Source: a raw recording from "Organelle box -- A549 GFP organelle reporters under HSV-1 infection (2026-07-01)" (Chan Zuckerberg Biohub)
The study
Live A549 human lung adenocarcinoma cells, each well carrying one GFP-tagged organelle marker, are left uninfected or given mCherry-tagged herpes simplex virus 1 (HSV-1) at MOI 3 and imaged on a spinning-disk confocal.

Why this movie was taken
It is one of 16 infected fields with the ACTB marker (well B4); 9 uninfected fields (well A4) are the control. It was not chosen for what it shows. Top left: GFP-tagged ACTB, actin cytoskeleton marker, maximum projection that may not span the cells' whole depth. Top right: label-free phase reconstructed from brightfield, one plane. Bottom left: the virus's mCherry, which fills infected cells, one plane. Bottom right: Hoechst (DNA), one plane. Seven frames, at 0, 3, 6, 9, 12, 15 and 18 h after virus was added; 0.351 µm per pixel. Fluorescence is reduced in size and shown at gamma 0.7 with fixed contrast; the brightest parts can saturate. There is no correction for bleaching, drift or focus. Cells can move, divide or detach unseen between frames, and fields of one well may overlap and are not independent replicates.

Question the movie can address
What, if anything, changes in the actin marker, cell shape, viral mCherry and nuclei over 18 h after virus is added, and when?

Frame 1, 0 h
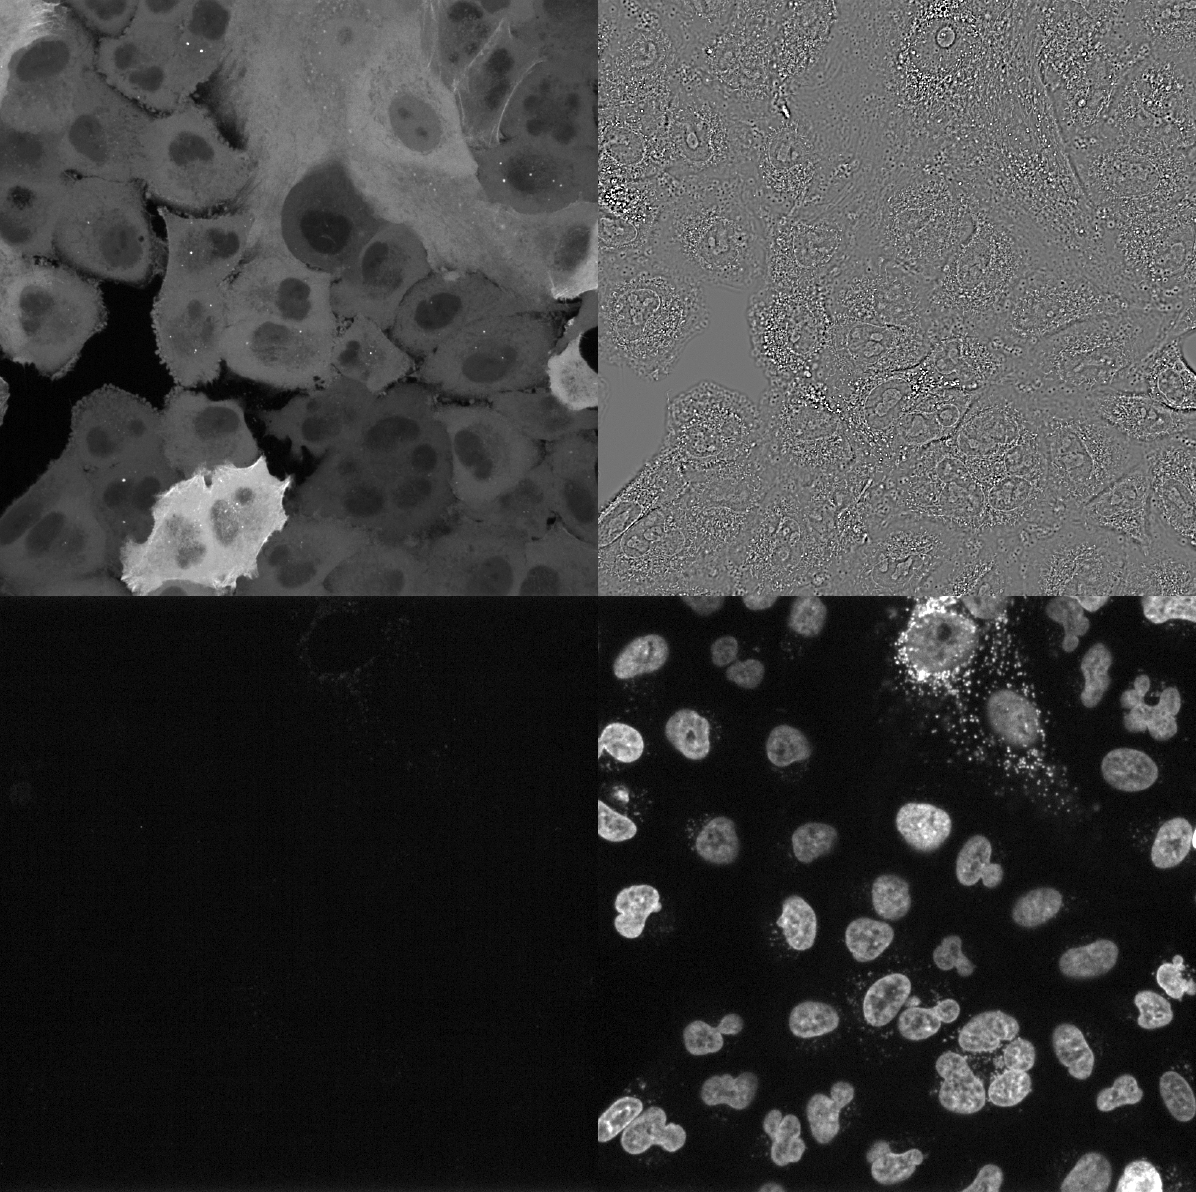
These A549 cells form a nearly confluent epithelial sheet, and their actin cycles between soluble monomers and filaments that hold cell shape, anchor adhesions and push edges forward. GFP-ACTB reports both pools: most cells show a diffuse cytoplasmic haze, probably largely monomer, with darker nuclei, while fine spikes and ruffles fringe the edges facing the cell-free gap, and a few long bundles cross cells near the top. Marker level differs widely between neighbours: a far brighter patch, probably two cells pressed together because it holds two separate lobed nuclei, adjoins a large, dim multinucleate cell. Each cell is best compared with itself.

HSV-1 is known from other work to fuse with the cell, send its capsid along microtubules to the nucleus, and express and replicate its DNA there, often rounding cells late. The movie asks whether and when actin, shape and nuclei change as viral mCherry appears.

At 0 h the cells look uninfected: they are flat and spread, and none is filled with mCherry. The faint mCherry specks around the nucleus of a very large, flat cell match its Hoechst-bright cytoplasmic granules, so they are probably autofluorescent or dye-laden lysosomes rather than viral expression. Many nuclei are already lobed or fragmented-looking, as in uninfected fields, so those shapes cannot later be credited to the virus.

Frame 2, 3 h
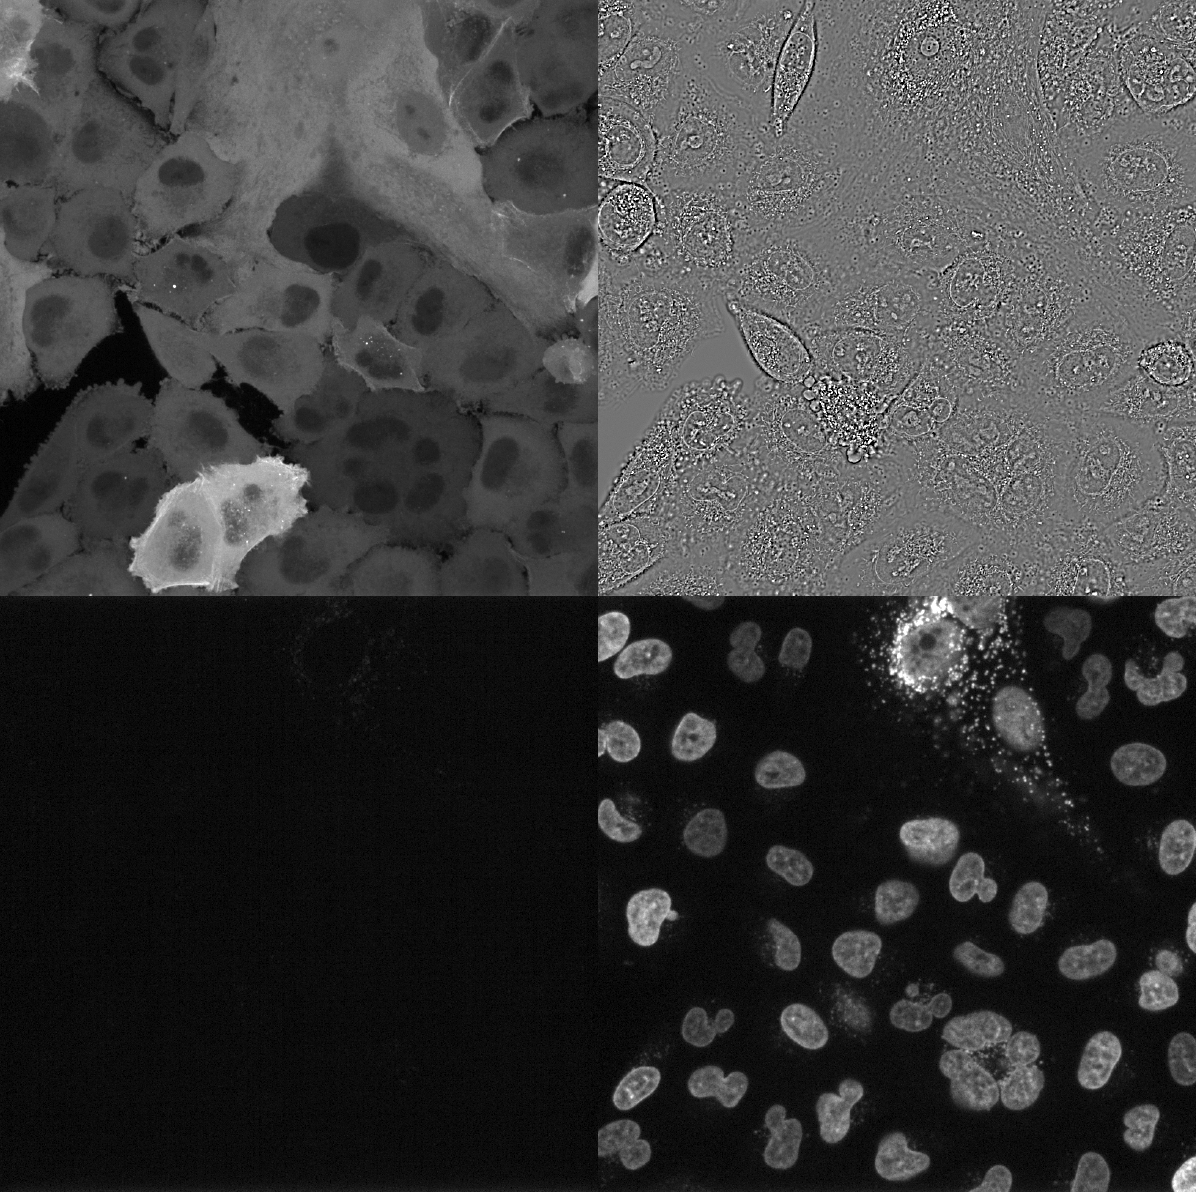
The cells still show no sign of viral gene expression, and most remain flat and spread while a few crawl and rearrange. No cell fills with mCherry; only the granule-matched specks around the large flat cell remain. In other work HSV-1 has entered and begun early transcription by 3 h, so infection may be under way below this reporter's detection.

GFP-ACTB keeps its haze and edge spikes as neighbours close the upper arm of the gap, probably by actin-driven protrusion. A boundary is now plain between the two members of the GFP-bright pair, each with its own lobed nucleus.

A few cells have become spindle-shaped or rounded and refractile. Beside the gap, a granular cell with almost no GFP-ACTB has contracted and is blebbing over a blurred nucleus. Blebs form where membrane detaches from a contracting actin cortex, which can be reversible, so this is not by itself evidence of death. Without mCherry, neither change can be credited to the virus. Most nuclei keep their texture and size, and pre-existing lobed nuclei persist. Their Hoechst signal has begun to fall, by about a quarter in the median nucleus against at most a tenth in uninfected fields, too little to interpret alone.

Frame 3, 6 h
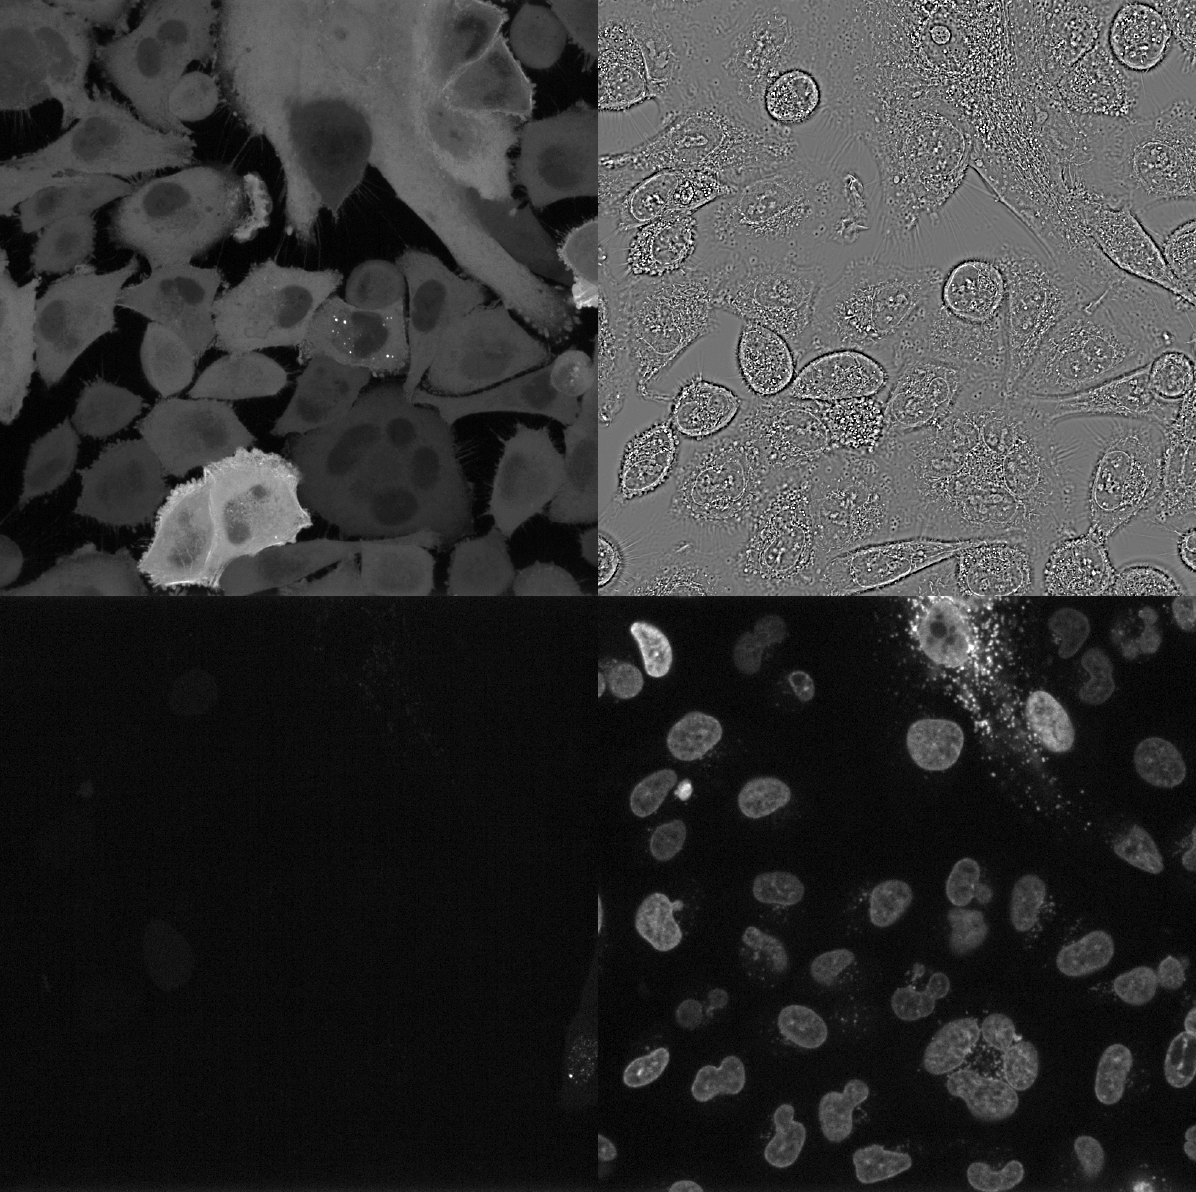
The sheet is coming apart: cells across the field pull in their margins faster than neighbours can fill the space, reversing the gap closure seen by 3 h. Cell cover falls from about 96% to 82%. Uninfected fields instead gain cover over the same hours, so the retraction belongs to the infected well rather than to imaging or crowding. GFP-ACTB shows wide new gaps with fine strands trailing from shrinking edges, probably retraction fibres still tethered to adhesions, and more cells are rounded and refractile. The bright pair and the multinucleate cell stay spread.

Viral mCherry is now clear in an oval cell beside the old gap, a rounded cell near the top, and an elongated cell at the edge of the field, and barely detectable in about two more. The first two were the spindle-shaped cells of 3 h, so their shape change may have been an early infection effect preceding visible mCherry.

Nuclei are changing too. The edge cell's nucleus is already hollow, with a Hoechst-bright rim and inner strands, and the top cell's is small and rimmed; both are consistent with viral replication pushing chromatin outward. Even unhollowed nuclei of nearly constant area have lost roughly half their Hoechst signal since 0 h, against about a fifth in uninfected fields; altered chromatin, dye loss or focus could contribute. Most retracting cells lack detectable mCherry, so infection below detection is plausible.

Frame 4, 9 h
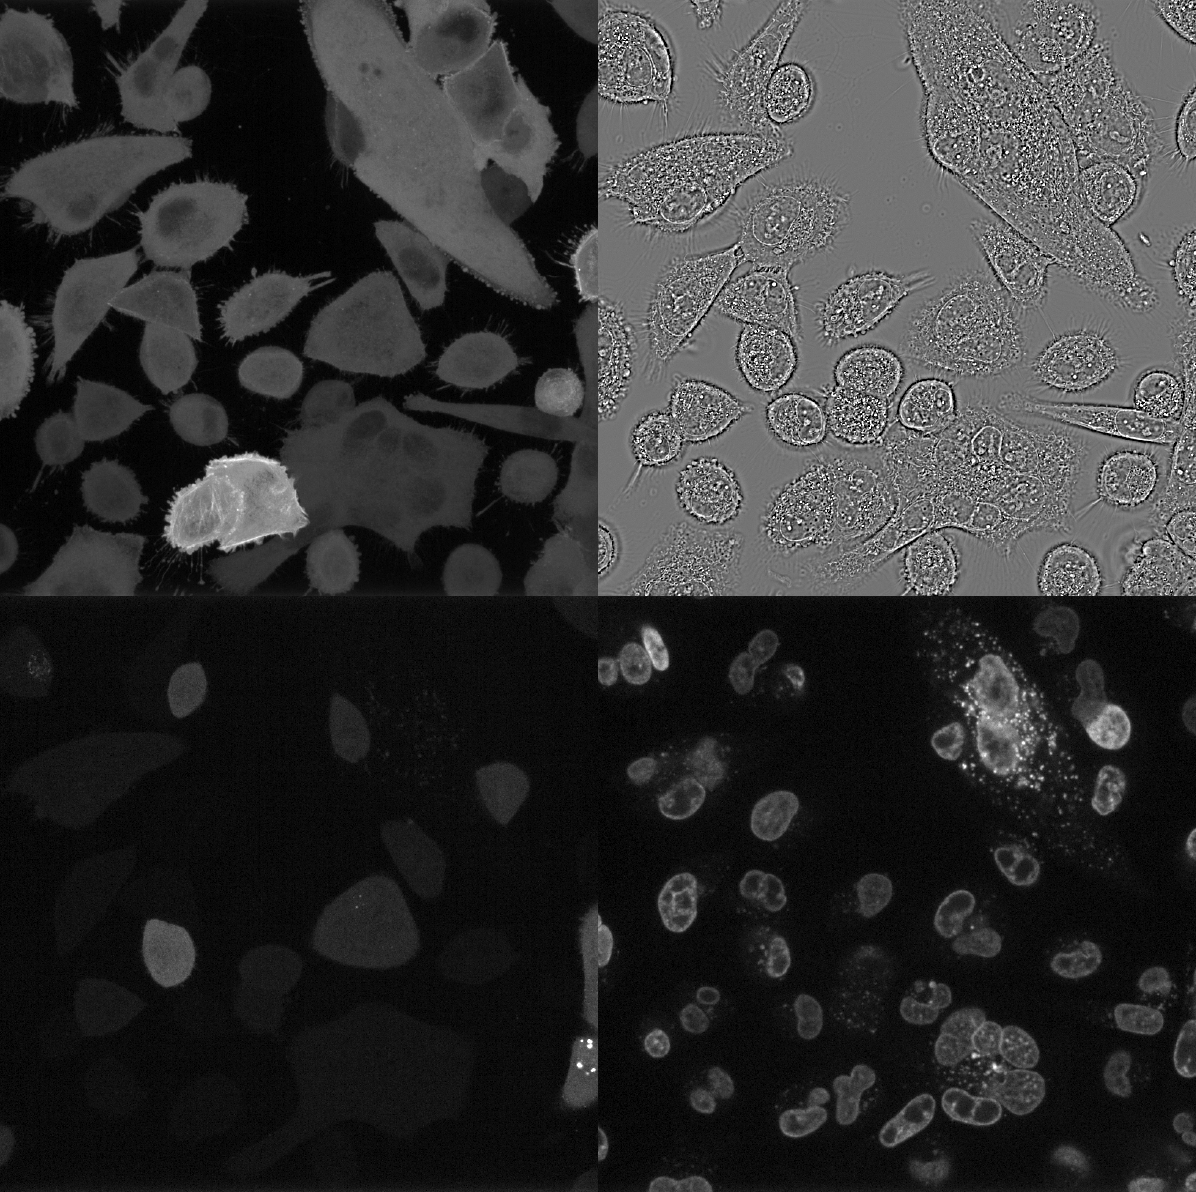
Infection has become widespread in the sheet: viral mCherry now fills well over a dozen cells at very different levels, as expected if they began expressing viral genes at different times or received different doses. The oval cell by the old gap, faint at 6 h, is now among the brightest, and the multinucleate cell is faintly filled. Many cells that retracted before showing mCherry now carry it, favouring infection below detection as the cause; uninfected fields keep spreading and show no mCherry.

Cells have lost most neighbour contacts and shrunk into ovals or spindles, and cover has dropped to about 59%. GFP-ACTB keeps its spikes and trailing fibres, so filaments persist; fading nuclear shadows probably reflect thicker cytoplasm in the projection. In infected fibroblasts, adhesion and matrix proteins decline by 8 h through viral host shutoff (PMC7925104), which could weaken anchorage here too, though nothing in the movie reports adhesions. A brightly mCherry-filled triangular cell remains broad, so shape and reporter level are not tightly coupled. In the GFP-bright pair the left cell, which shows more actin bundles, is faintly mCherry-filled while its partner is not yet.

Several nuclei now have Hoechst-poor hollows bounded by bright rims and partitions, probably viral replication compartments displacing host chromatin, as live imaging in other cells shows over these hours (PMC6832731).

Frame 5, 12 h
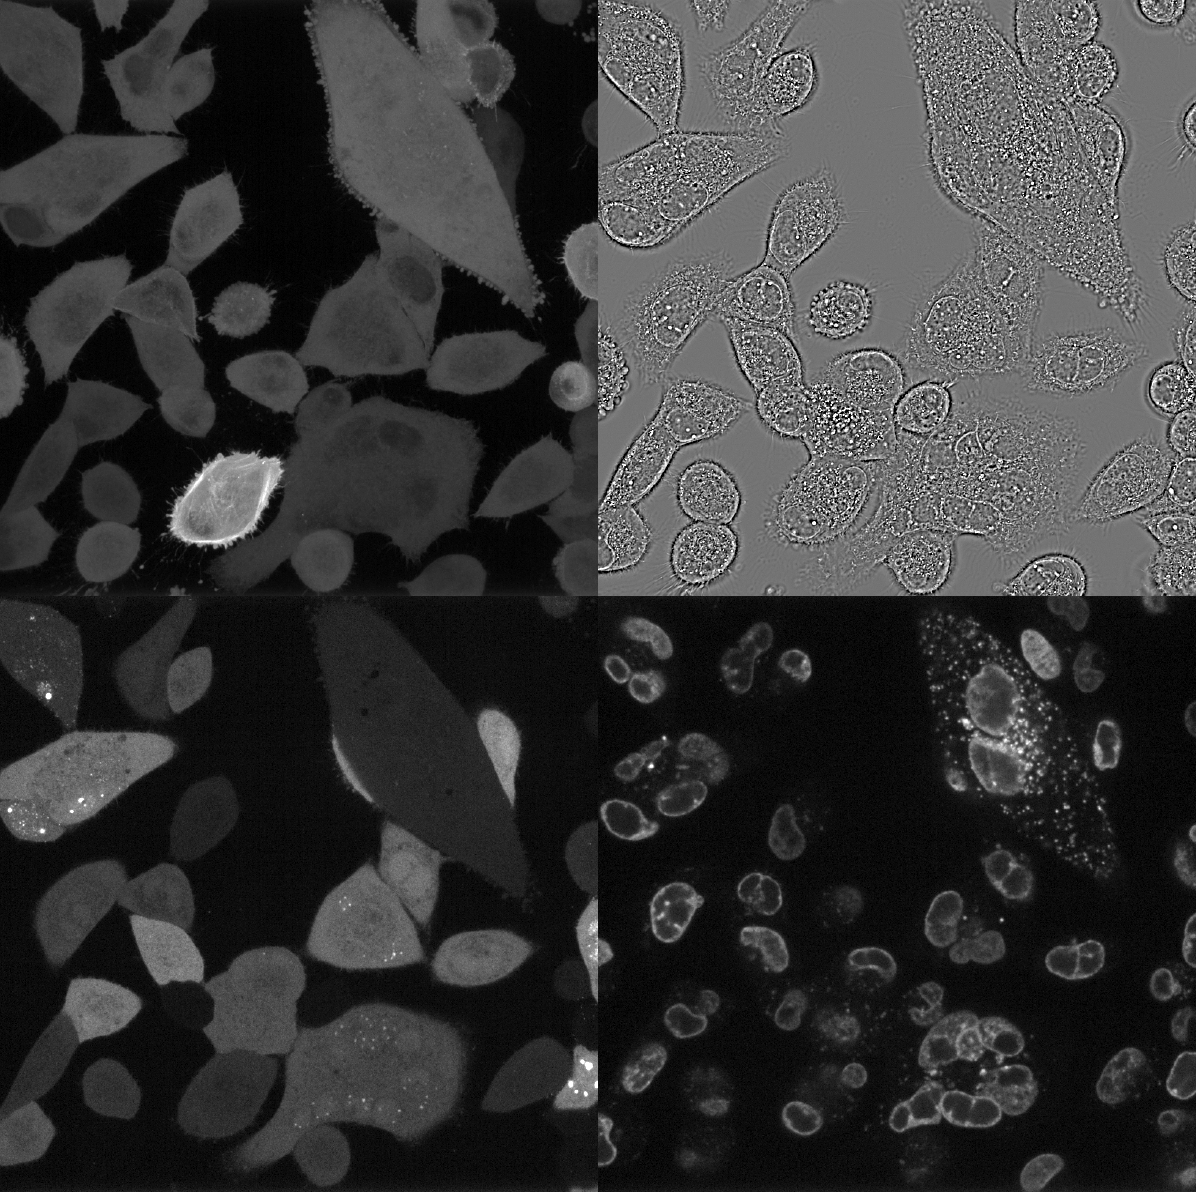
Viral gene expression rises steeply across the sheet: the field's mean mCherry climbs about eightfold above background, and most cells that were dim at 9 h now fill strongly. The bright oval cell by the old gap nearly doubles, a smaller relative gain than in cells that started dimmer, while the oval near the top gains only about half, suggesting that some early cells are slowing. The giant flat cell and the GFP-bright cell fill faintly, so their lag probably reflects later or slower expression. A few cells remain almost without mCherry, including one that has rounded up, so rounding does not require strong reporter expression. Bright mCherry puncta appear in several cells, perhaps reporter collecting in lysosomes.

Retraction has stopped: cell cover is unchanged at about 59%. Several isolated ovals have re-extended tapered ends and touch neighbours, with fewer trailing fibres, so infected cells can still remodel actin. The GFP-poor cell that blebbed at 3 h has flattened again between neighbours and fills with mCherry, so its blebbing was not terminal. The GFP-bright pair is now one compact, bundle-rich oval filled evenly with mCherry; fusion, overlap or loss of a partner could explain this.

Hoechst-poor nuclei with bright rims and septa are now common, consistent with expanding replication compartments, although the giant cell's nuclei still keep more internal chromatin signal.

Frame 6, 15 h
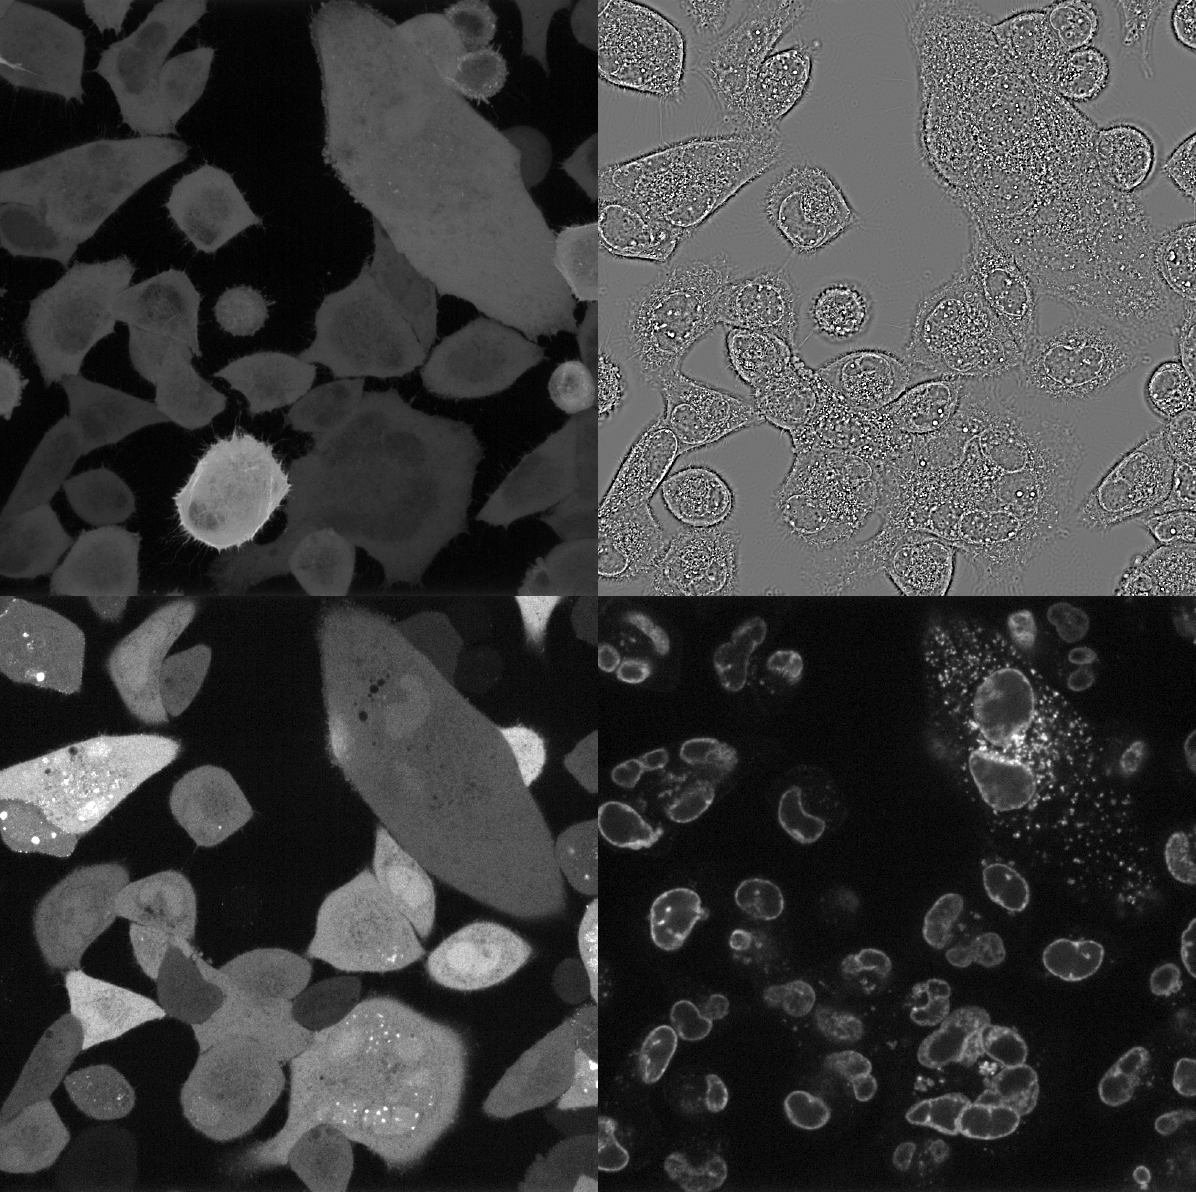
Viral gene expression continues to build: mCherry rises in most cells, including the giant flat cell, while the rounded, nearly mCherry-free cell stays that way. In several cells, notably the oval one beside the triangular cell, the nucleus now outshines the cytoplasm, probably because reporter accumulates in nuclei whose chromatin has been pushed aside; a thicker nuclear region could contribute. Hoechst-bright rims around emptied interiors persist. More mCherry puncta appear in the long left cell.

Actin changes most in the GFP-bright cell, which rounds up and exchanges most of its bundles for a smoother haze with radial spikes as its mCherry triples; a few straight bundles remain along its flanks. This suggests bundle disassembly, though rounding could hide bundles in the projection. Two nuclear profiles lie within its outline, favouring fusion or overlap over loss of a partner.

There is no general collapse: the giant cell broadens its lower end, and the GFP-poor cell extends further between its neighbours. Its mCherry is about 1.5 to 3.5 times theirs, with sharp steps at the borders, and GFP-ACTB has not equalised either, so these touching infected cells have not merged their cytoplasm.

